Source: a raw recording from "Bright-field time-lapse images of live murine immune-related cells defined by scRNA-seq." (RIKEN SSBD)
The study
The depositors filmed single live mouse cells in bright field, then isolated each with an automated cell picker and profiled it by single-cell RNA sequencing, which gave its type. One set covers three cell lines (T cell, leukemia, hematopoietic progenitor), the other primary blood CD4+ T, CD8+ T and B cells.

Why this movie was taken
It is one of many single-cell recordings pairing label-free images with a sequencing-defined type; it was not chosen for a particular event. This cell was assigned to the hematopoietic progenitor line; the three lines were imaged as a mixture (inferred from the file name). No treatment, stimulus or control is recorded; medium, temperature and substrate are unknown. Greyscale transmitted light, Nikon Ti2-E inverted microscope, 20x objective, one focal plane, no fluorescent marker: brightness is optical contrast and depends on focus. 30 frames, 1 min apart, 0 to 29 min. The field is a 32 x 32 µm crop, enlarged 4x to 0.08 µm per pixel, with fixed contrast and no averaging. The crop appears re-centred on the cell in each frame (inferred), so travel across the dish cannot be read.

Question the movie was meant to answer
What do the shape, outline and internal texture of this cell look like over 29 min, and do they change?

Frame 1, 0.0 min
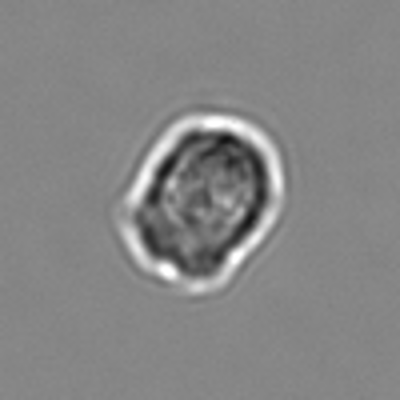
A hematopoietic progenitor is an immature blood cell whose large nucleus fills much of the cell, surrounded by a thin layer of cytoplasm packed with ribosomes and mitochondria. Under the plasma membrane lies the cortex, an actin mesh that myosin II keeps under tension. In blood cells generally, even cortical tension rounds the cell up. Local actin polymerization pushes out ruffles or lobes, while places where the membrane detaches or the cortex weakens swell into pressure-driven blebs. With no stimulus recorded, the movie probes this cell's spontaneous shape changes, which its RNA profile can later be set beside.

The cell now is intact and polarized in shape, roughly 12 by 14 µm. One end is smooth and domed, as expected where the cortex is evenly taut, while the opposite end bulges into two blunt lobes with a notch between them. The mottled, rounded region filling the domed end is probably the nucleus with overlying organelles, and the lobes look more uniform, suggesting cytoplasm with few large organelles. The sharp, continuous refractile edge argues against lysis. A single frame cannot tell whether the lobes are blebs or actin-driven protrusions, or whether they mark a front or a rear; how quickly they change should help.

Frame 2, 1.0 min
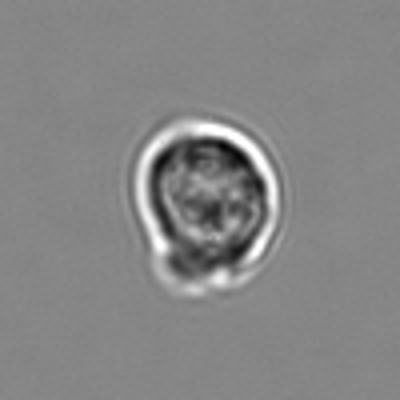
The progenitor is remodelling its lobed end within a minute while the rest of the cell rounds up. The broad shoulder that carried one lobe has gone, the body is now a nearly circular dome, and the protrusive end has narrowed to a small blunt lobe beside a notch, with a thin, faint rim of cytoplasm on the other side. The cortex has probably pulled part of the lobed cytoplasm back into the body under myosin tension while the membrane bulged out again nearby. The cell may also have turned or rolled, so the lobes cannot be matched one to one between frames.

Protrusion stays confined to one end, so the cell keeps its polarity even as individual lobes change. Turnover within a minute fits both blebs and actin-driven ruffles in other blood cells, so it does not settle which these are. The mottled interior is rearranged too, through organelle movement, rotation or a slight focus change, and the edge remains intact.

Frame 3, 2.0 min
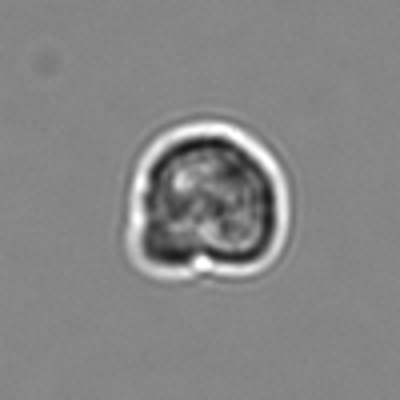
The progenitor has shortened along its long axis and spread sideways, going from about 12 by 14 µm to roughly 13 by 13 µm. Its lobe has become a broad corner of cytoplasm beside the notch, set off from the flank by a shallow dent. Probably the cortex contracted along the axis and pushed cytoplasm into the wider lobe, though a roll or tilt of the cell could also change this outline. The lobe's edge, faint a minute ago, is now as crisp as the rest, so the lobe has either thickened or moved into focus.

A notch has been present in all three frames while the lobes around it changed. If it is the same one, it may be a fold or a locally stiffer, contracted strip of cortex between bulges. It indents only one side, which gives little support for a division furrow. A curved internal boundary now lies close to the cortex on the other side of the notch, probably the nuclear edge, suggesting that the nucleus has shifted or turned.

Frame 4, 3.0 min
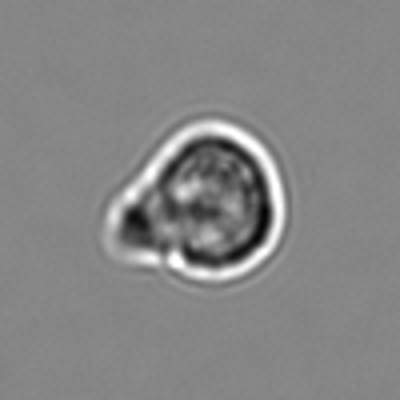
The progenitor has drawn its broad corner of cytoplasm out into a distinct blunt lobe, projecting roughly 4 µm from a rounder body, and the cell is now about 14 µm long. The mottled, probably nuclear region stays in the body, while the lobe holds one dense dark patch near its tip beyond a paler base. This suggests that cytoplasm, perhaps with some organelles, flowed or was squeezed into the lobe while the large, stiff nucleus stayed behind.

The notch now marks the lobe's base, and the opposite flank runs straight to slightly concave, so the cortex probably tightened around this junction. The narrowing is lopsided and no second nucleus-like region is visible in the lobe, so division remains poorly supported. The lobe's outer edge is fainter again, perhaps because the tip is thinner or out of focus.

If this is the same lobe reshaped, it has outlasted many blebs, which in other cells typically retract within one to two minutes (PMC4632591). That leans toward an actin-supported protrusion or a uropod-like rear, but one-minute sampling could miss a retraction and regrowth.

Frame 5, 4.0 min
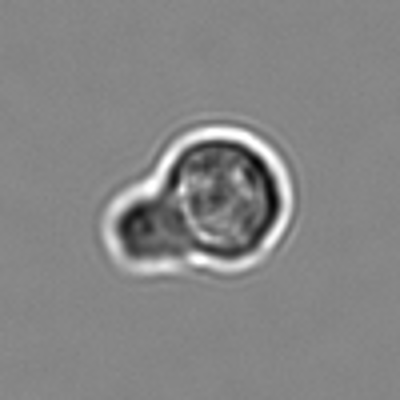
The progenitor is moving more cytoplasm out of its body and into the lobe. The body has narrowed by a little under 1 µm, to roughly 11.5 µm across, while the lobe has broadened to roughly 7 µm and the whole cell is now about 15 µm long. Cortical tension around the body is probably squeezing cytoplasm into the lobe, although a roll that shows the lobe more fully in profile could add to this.

Both flanks now bend inward at the lobe's base, forming a wide neck where the cortex may be contracted. A smooth curved boundary, probably the nuclear edge, separates the mottled region from the lobe. What looks like one intact nucleus kept to one side argues further against division, since the envelope breaks down in mitosis.

The shape resembles the "hand-mirror" form of polarized lymphoid cells, whose handle is often a uropod. Hematopoietic stem and progenitor cells also form a uropod when they polarize to migrate (PMC7010256). Continued growth makes one short-lived bleb less likely, but without visible travel the lobe could still be front or rear.

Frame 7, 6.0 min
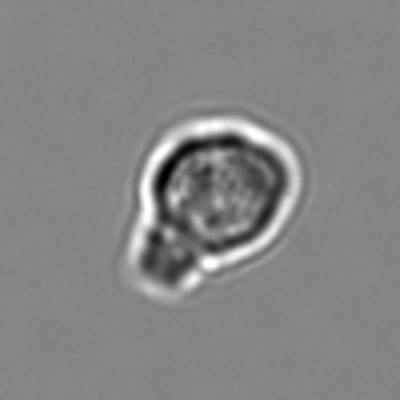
The progenitor stops filling its lobe and begins to bulge at the opposite pole instead. In the first minute the lobe narrowed by roughly 0.5 µm while the body widened by about as much and the whole cell stayed near 15 µm long, so some cytoplasm probably returned from the lobe to the body. By 6 min the body had narrowed again and the cell was nearer 16 µm long. A lobe dipping out of focus, as its faint tip suggests, could exaggerate the loss.

The pole opposite the lobe pushed out a small corner with a weak edge at 5 min, which became a smooth shoulder by 6 min. This fits a bulge at a softer patch of cortex that then regained tension, and shows that shape change is not strictly confined to one end.

At 5 min a dark band continuous with the body's rim crossed the lobe's base, and by 6 min it was patchier. It could be a tight neck, the body overlapping the lobe, or old cortex left beneath a bleb.

The lobe then swung about 30° by 6 min, because the cell turned or the lobe slid around the body. Its persistence through three minutes of reshaping favours a supported, uropod-like structure over a single short bleb. Stable blebs that keep a cell pear-shaped are known in zebrafish embryonic progenitors (PMC4328143), so front, rear and mechanism remain unresolved.

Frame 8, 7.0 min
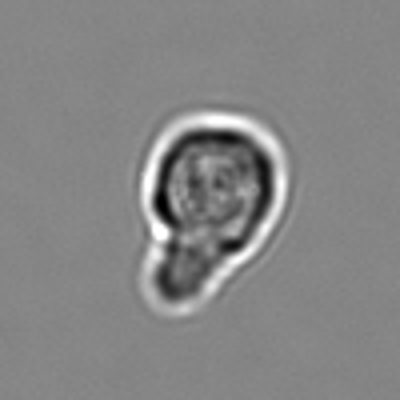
The progenitor has drawn in the shoulder opposite the lobe and lengthened the lobe by about 1 µm. The pole there is now an even dome, while the body's width hardly changed and the whole cell is only slightly longer, near 16 µm. Cortical tension probably evened out over the body and pushed the shoulder's cytoplasm toward the lobe, whose tip is now rounder and more continuously outlined. A lobe swinging further into the focal plane could also look longer.

The sharp crease at the lobe's base has switched sides: the formerly notched flank is now a smooth concave slope, and the opposite flank is pinched. Either the cell rolled about its long axis, which the rearranged interior would fit, or the crease relaxed on one side as another formed. This weakens my earlier idea of one fixed, stiff strip of cortex, unless the cell rolled. The probable nucleus remains in the body, with paler, granular cytoplasm between it and the neck, perhaps containing organelles.

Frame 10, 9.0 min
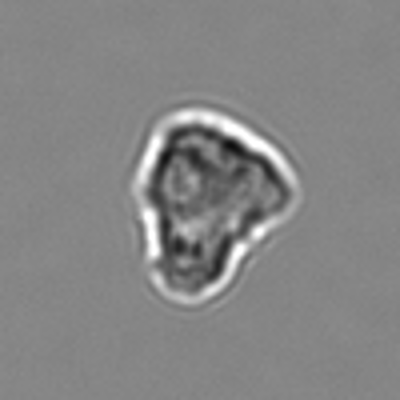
The progenitor has lost its smooth, domed body and pushed out a second protrusion, while its first lobe shortened. At 8 min the body was still rounded and the sharp crease at the lobe's base had relaxed into a gentle slope. By 9 min one flank projects as a blunt wedge with a faint tip, the opposite flank has a small corner, and the whole cell is about 13 µm wide and roughly 1 µm shorter. Pressure-driven blebs are usually rounded, so this angular outline with nearly straight edges leans toward actin-driven protrusion, or cortex pulled taut between adhesion points. A roll revealing a hidden protrusion remains possible.

The lobe persists, about 1 µm shorter and near 6 µm wide as before, so some of its cytoplasm may have moved into the wedge. Coarse dark and pale granules filled it at 8 min and remain near its base at 9 min. They are probably organelles that moved in or came into focus. My early description of the lobes as more uniform and organelle-poor therefore no longer holds. Organelles behind the nucleus would suit a uropod, but not prove one. The probable nuclear boundary is hard to trace at 9 min, perhaps because the nucleus deformed or left focus.

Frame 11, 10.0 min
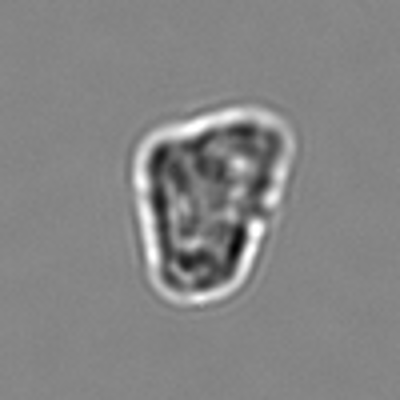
The progenitor has filled in its neck and spread into a tapered, almost trapezoidal shape, so body and lobe are no longer clearly separate. The wedge on one flank has been replaced by a blunt, rounded shoulder nearer the pole opposite the lobe. Either the wedge retracted as actin drove a new bulge beside it, or the same protrusion slid around the cortex; a roll could also contribute. The former dome now dips slightly between two corners, which suggests locally uneven cortical tension.

The small corner on the other flank has straightened out, the lobe has widened by roughly 1 µm, and the whole cell has lengthened by about 1.5 µm to some 16.5 µm. Cytoplasm has probably spread into the lobe as the neck relaxed. The outline encloses about 5 to 10% more area than a minute ago, the largest so far, so the cell probably flattened as well, unless it turned a broader side into view. One sharp crease remains, on the flank below the shoulder, so the relaxation is lopsided and still unlike a division furrow. Dark granules persist in the lobe, supporting organelles there rather than a momentary focus effect, but the nuclear edge remains untraceable.

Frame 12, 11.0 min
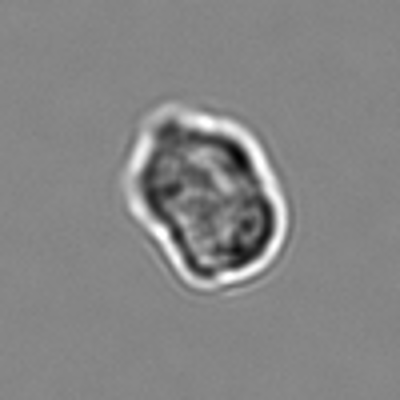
The progenitor has pulled in its broad shoulder and become a compact, slightly waisted oval, roughly 15 by 10.5 µm instead of about 16 by 13 µm. Its outline encloses less area, so the cortex probably contracted and thickened the cell out of the imaging plane. A roll showing a narrower side could do the same.

The sharp crease has opened into shallow dents on both flanks. A waist this weak, with no paired nuclei visible, still gives little support for division. The end that probably corresponds to the lobe is now broad and round, with dark granules near its edge. If the match is right, the lobe has merged into the body, which weakens my earlier case for a stable uropod.

At the opposite end, a small blunt corner with a faint edge now projects, probably a thin new actin protrusion or a small bleb. The reshuffled interior and tilted long axis prevent matching individual protrusions with confidence.

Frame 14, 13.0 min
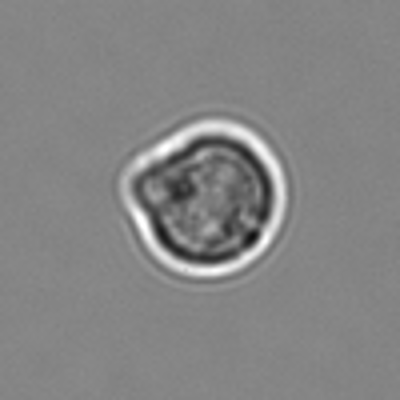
The progenitor has rounded up, then started protruding again from one side. Within the first minute it went from a waisted oval to a nearly circular body about 12 µm across, losing both flank dents and its broad second end. A cortex under more even tension would do this, although an elongated cell turning end-on could look similar. Rounding also precedes mitosis, but no condensed chromosome plate is visible and protrusion continues.

At 12 min only a small, faint-edged bump broke the circle, perhaps the corner seen at 11 min after the cell turned. By 13 min it is a broader, blunt wedge with a crisp edge, so it has probably filled with cytoplasm or moved into focus. Dark granules sit at its base behind a paler tip, suggesting organelles near the opening. Its straight sides lean toward actin support, but a bleb rebuilding its cortex remains possible.

The large lobe has been absorbed, so my uropod-like reading now looks wrong as a lasting structure.

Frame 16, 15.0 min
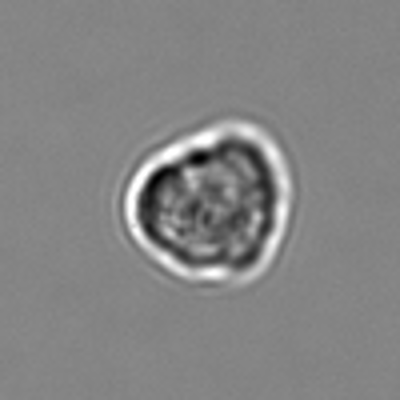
The progenitor has spread its single wedge into a broad shoulder, then lost its round body as other parts of the edge bulged. By 14 min the wedge's narrow tip is gone and its base has widened, leaving a sharp crease on just one flank. Cytoplasm has probably flowed in as the junction relaxed. This rounding within a minute weakens my use of the wedge's straight sides as evidence for actin support.

By 15 min the cell is a blunt triangle, still about 13 µm across: the former shoulder forms one corner, the flank beside it has flattened, and a small, faint-edged bulge next to a notch has appeared at another corner. Uneven cortical tension, with softer patches bulging between tauter stretches, would explain this, though a roll could too. Protrusion at several sites suggests no stable front at this moment, and the brief rounding did not continue toward mitosis. The interior is rearranged again, with no traceable nuclear edge.

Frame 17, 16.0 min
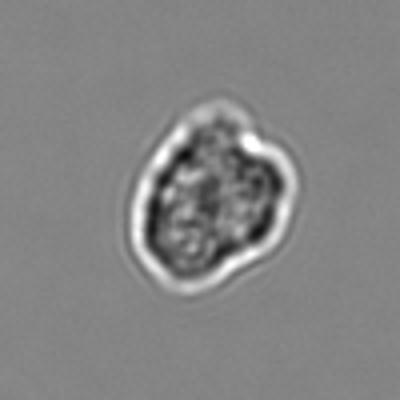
The progenitor has abandoned its triangular form and pushed a blunt new lobe from one end, lengthening from about 13 to 15 µm while staying roughly 13 µm wide. The lobe is about 5 µm across and stands out about 3 µm within one minute. That speed suits either cytoplasm squeezed through a softened patch of cortex or rapid actin-driven protrusion. Fine granular texture reaches well into the lobe, so it is probably not a freshly inflated, organelle-free bleb. Its weak outer edge suggests a thin or out-of-focus tip.

A sharp crease marks the lobe's base on one flank only, while the other flank runs smoothly into it, repeating the lopsided junction of earlier lobes. The small bulge seen at 15 min is no longer distinct, and a shallow dent lies in the flank away from the lobe. These offset indentations suggest uneven cortical contraction, or a roll, rather than a division furrow. One dominant protrusion is back, but without visible travel it need not be a front.

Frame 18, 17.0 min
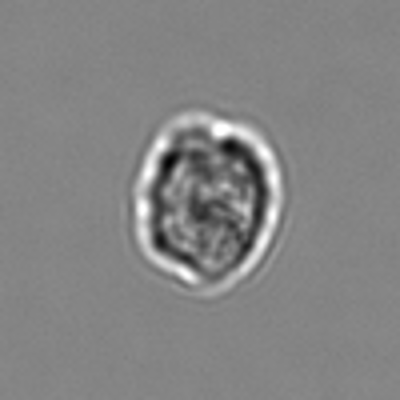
The progenitor has largely pulled back its new lobe and tightened into a smoother oval. The lobe that stood out about 3 µm a minute ago is now a low, faint-edged cap, and the cell has narrowed from about 13 to 12 µm. The crease at its base persists but is shallower, and the bulging flank beyond it has become an even curve with no dent. The cortex there probably regained even tension and returned cytoplasm to the body. The smaller outline suggests that the cell also thickened out of plane, or rolled to a narrower side.

Growth and partial retraction within about two minutes fit a bleb cycle, so the granular texture at 16 min was weaker evidence against a bleb than I suggested. A retracting actin-driven lobe remains possible.

At the opposite pole, a blunt corner with a weak edge now projects beside a slight dent, perhaps where the cortex is softening. Mild bulges at both ends again argue against a fixed front. The interior is rearranged, with no clear nuclear edge.

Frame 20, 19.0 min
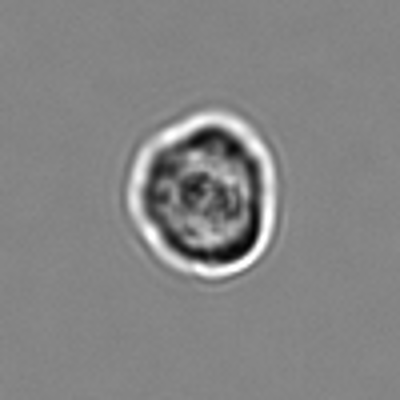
The progenitor has pulled in the bulges at both poles, then become angular again without sending out a distinct lobe. By 18 min it had shortened from about 15 to 13.5 µm with almost no change in width. The blunt corner at one pole had become an even dome, and the cap at the other remained only as a flattened, faint-edged shoulder. The cortex probably regained tension and returned cytoplasm to the body. This completes a short protrusion cycle, which suits blebbing but does not exclude actin-driven lobes.

By 19 min the flattened pole has risen into a blunt peak, with a nearly straight to slightly hollow flank leading to a side shoulder. Local cortical contraction beside softer patches could produce this, as could a roll. The crisp edge all round suggests a rounder, thicker margin, or a focus shift.

Dark granular material now clusters centrally within a paler zone, perhaps organelles or nuclear texture. It forms no clear chromosome plate, so mitosis remains unsupported.

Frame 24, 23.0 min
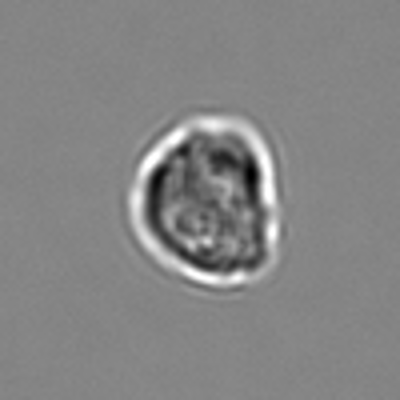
The progenitor has run another short protrusion cycle on one flank, growing and losing a small lobe within about two minutes. At 20 min it was a compact polygon with a pale, thin crescent under one corner, perhaps where cytoplasm was filling in behind lifting membrane. By 21 min a lobe about 5 µm wide and just over 1 µm high stood on that side, creased at both edges. It had gone by 22 min. This timing and low, rounded form suit a bleb whose rebuilt cortex contracted, although an actin-driven ruffle or a roll remains possible.

By 23 min that flank is flattened, with a shallow notch and faint-edged corner, and the nearest pole has a weak-edged cap, so softer patches may be bulging again.

A rounded, mottled region with a curved margin at 20 and 22 min is probably the nucleus. Its return suggests that the edge was earlier hidden by focus or orientation rather than lost, further weakening any case for mitosis.

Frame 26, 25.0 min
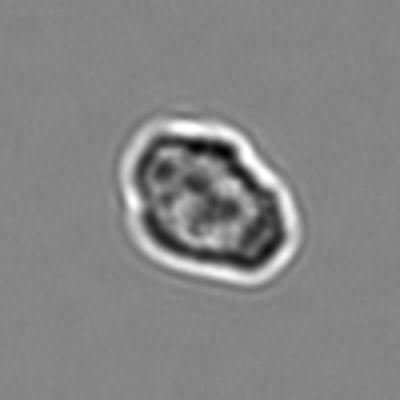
The progenitor has bulged at several corners, then narrowed and lengthened. At 24 min it was a blunt triangle about 13.5 µm across: the notched flank had straightened, the weak-edged cap had risen into a peak, and a blunt lobe stood out about 2 µm from the opposite flank. By 25 min the lobe and peak are no longer distinct, and the cell is an angular oval of roughly 15.5 by 11.5 µm. The cortex probably tightened along the flanks and pushed cytoplasm toward the ends. Its outline encloses slightly more area, about 5%, so sideways squeezing need not be the whole cause; some flattening, or a roll, could also contribute.

The lobe arose on the flank without the notch and cap, so those features did not predict where this bulge would form. Two shallow dents now sit about 6 µm apart along the long axis, unlike a single division furrow.

Coarse dark patches lie in a paler interior, perhaps chromatin or organelles. The thicker dark rim suggests a focus change, so this need not be internal reorganization, and no chromosome plate is visible.

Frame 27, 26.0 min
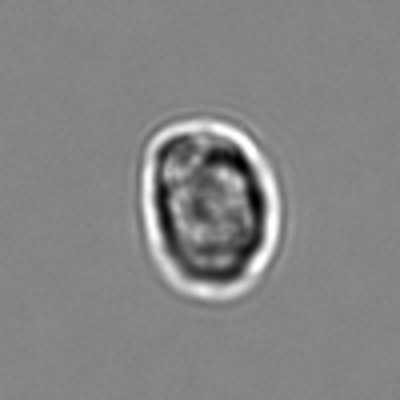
The progenitor has smoothed its angular outline into an even oval, probably because cortical tension became more uniform. It has shortened from about 15.5 to 14.5 µm and narrowed by a little under 1 µm, to roughly 11 µm. The outline therefore encloses about 10% less area, so the contracting cortex probably also thickened the cell out of the imaging plane, unless the cell turned a narrower side into view. Both flank dents are gone, and only a faint flattening remains beside one pole. Indentations that vanish within a minute fit transient cortical contraction, or a change of view, rather than a division furrow. The long axis has also swung by roughly 40°, so the cell probably turned, though redistribution of cytoplasm between its ends could produce the same change.

A rounded, mottled region again fills the middle, probably the nucleus. A dark arc bounds it near one pole, with a thin, paler cap between the arc and the cell edge. This cap could be ordinary cytoplasm over the nucleus, or a shallow bleb where membrane has lifted ahead of the older cortex. The coarse dark patches of 25 min are less distinct, which suggests that focus or orientation shaped them and weakens their reading as chromatin.

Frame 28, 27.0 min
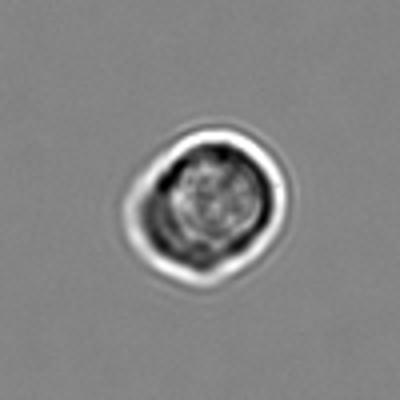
The progenitor has pulled in its ends and rounded up, from an oval of about 14.5 by 11 µm to a blunt, cornered body roughly 13 by 11 µm. It shortened with little widening, and its outline encloses about 7% less area. Shifting cortical tension probably drew the ends in and thickened the cell slightly out of the imaging plane. A turn showing the cell closer to end-on remains possible.

A round, mottled region a little over 7 µm across, probably the nucleus, now has a nearly continuous margin and lies against one smooth side of the cell. This is among the clearest evidence so far for an intact interphase nucleus, and further weakens mitosis. The displaced cytoplasm forms a crescent on the other side, bounded by a faint-edged shoulder and a blunt corner with a dark granule behind it, perhaps an organelle.

Curved bands in the crescent run parallel to the nuclear margin. They could be organelles packed around the nucleus, old cortex left beneath lifted membrane, or diffraction fringes. The pale cap and dark arc of 26 min cannot be matched to them with confidence, so that possible bleb remains unconfirmed.

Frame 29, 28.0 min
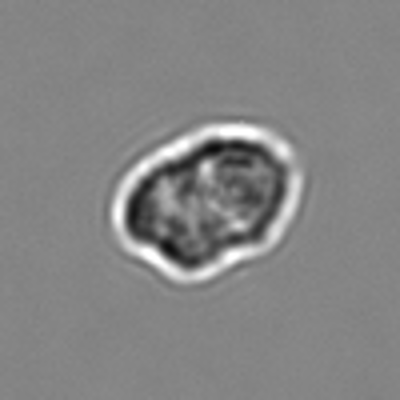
The progenitor has stretched from a blunt body of about 13 by 11 µm into an irregular oval of roughly 15.5 by 11 µm. It lengthened by over 2 µm without narrowing, and its outline encloses about 15 to 20% more area. Squeezing across the flanks alone would not do this, so the cell probably flattened as it pushed cytoplasm into its ends, or turned from a more end-on view to show its full length. The faint-edged shoulder beside the crescent is now a full, crisp-edged end, suggesting that it thickened or came into focus.

The blunt corner appears to have persisted as a broader flank lobe, set off by shallow dents on both sides. Local contraction beside a softer patch would produce this, but the outline cannot separate a bleb from an actin-driven protrusion.

The nuclear margin is no longer continuous; only a partial curved boundary remains toward one end. The nucleus may have deformed or left focus, and no chromosome plate is visible. The crescent's curved bands have also gone, which gives no support to persistent old cortex there.

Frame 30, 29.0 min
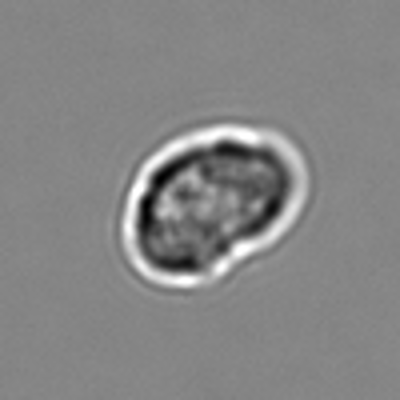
The progenitor has merged its flank lobe into one end and become a bean-shaped cell, still about 16 by 11 µm. The dent between lobe and end has filled out and the opposite flank is now evenly convex, leaving one indentation on the lobe's far side. Cytoplasm probably spread into the softened junction while the cortex stayed contracted at the remaining dent, though a roll could also hide the lobe. The opposite end is fuller with a weaker edge, perhaps a new shallow bulge or a margin leaving focus. The one-sided dent, with no paired nuclei or chromosome plate, does not support division; no complete nuclear margin is traceable.

Over 29 minutes, the cell stayed intact while its outline repeatedly changed within a minute or two and its protrusions moved between sites. This suggests an active, unevenly tense cortex without a lasting front or uropod. Blebs, actin-driven lobes and rolling remain inseparable here, and the internal texture is too focus-dependent to establish organelle movements.

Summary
A hematopoietic progenitor's shape depends on actomyosin cortical tension, internal pressure and actin polymerization. In blood cells generally, even tension rounds the cell, while softened cortex or local actin growth makes it protrude. This cell stayed intact and kept reshaping for 29 minutes.

It began with two blunt lobes at one end (0 min). From 3 to 9 min it carried one large lobe on a rounder body that held the probable nucleus. By 10 min the neck had filled in and the cell reached its largest outline; by 12 min it was nearly circular and close to its smallest. A wedge then grew (13 min) and broadened into a shoulder (14 min). Later bulges were briefer: one lobe stood out at 16 min and had largely retracted by 17 min, and another came and went between 20 and 22 min. The cell then alternated between angular, oval and rounder forms, ending bean-shaped (29 min). Shifting cortical tension probably drove much of this, but neither cortex nor actin was labelled. The cell may also have rolled: in another recording of this line, a particle at the cell's edge shifted tens of degrees or more around it between many frames.

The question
The movie answers this partly. The outline clearly changes, often within a minute: lobed at 0 min, hand-mirror-shaped at 4 to 8 min, round with one wedge at 13 min, angular and notched at 23 min, and bean-shaped at 29 min. Its dimensions ranged from about 12 µm across when round to 16 by 11 µm when elongated. Its outlined area was about 30% larger at 10 min than at 12 min, so the cell flattened and thickened, or turned, as well as moving cytoplasm about.

The internal texture is mottled, with dark granules and a rounded, probably nuclear region, clearest at 4, 22 and 27 min. Its appearance changes too, but one focal plane cannot separate organelle movement or nuclear deformation from rolling and focus. The movie also cannot identify the protrusion mechanism or show migration. Other cells of this line, and one of the T cell line, also change outline within minutes in their own recordings, so such reshaping is not peculiar to this cell. Too few were compared to say what typifies the progenitor line.

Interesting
First, the early lobe lasted at least six minutes (3 to 9 min), whereas several later lobes lasted about two. Blebs in other cells typically retract within one to two minutes (PMC4632591), and hematopoietic progenitors form uropods when they polarize (PMC7010256), so the cell may have switched from a supported, uropod-like protrusion to blebbing. A stable bleb, as in zebrafish embryonic progenitors (PMC4328143), is an alternative for the early lobe. Confidence is low, given one cell and one-minute sampling. Faster imaging with F-actin and membrane reporters, with and without Arp2/3 or myosin inhibition, would test this.

Second, sharp creases repeatedly formed on one side of a lobe's base (6, 7, 14 and 16 min), though both flanks bent inward at 4 min and a small lobe was creased at both edges at 21 min. They could mark local myosin contraction, membrane folding or adhesion. I am fairly sure of the lopsidedness in those four views, but not of its cause, because rolling could hide a matching crease. Three-dimensional imaging of myosin and membrane would distinguish these.

Third, the probable nucleus stayed in the body while the lobe filled (3 to 7 min). The lobe already held a dark patch at 3 min, and coarse granules were plain in it from 8 to 10 min. A stiff nucleus may be held back at the neck while organelles pass. Confidence is moderate for the nucleus and low for organelle entry, because focus could reveal granules already there. DNA and mitochondrial dyes in confocal stacks would test it.

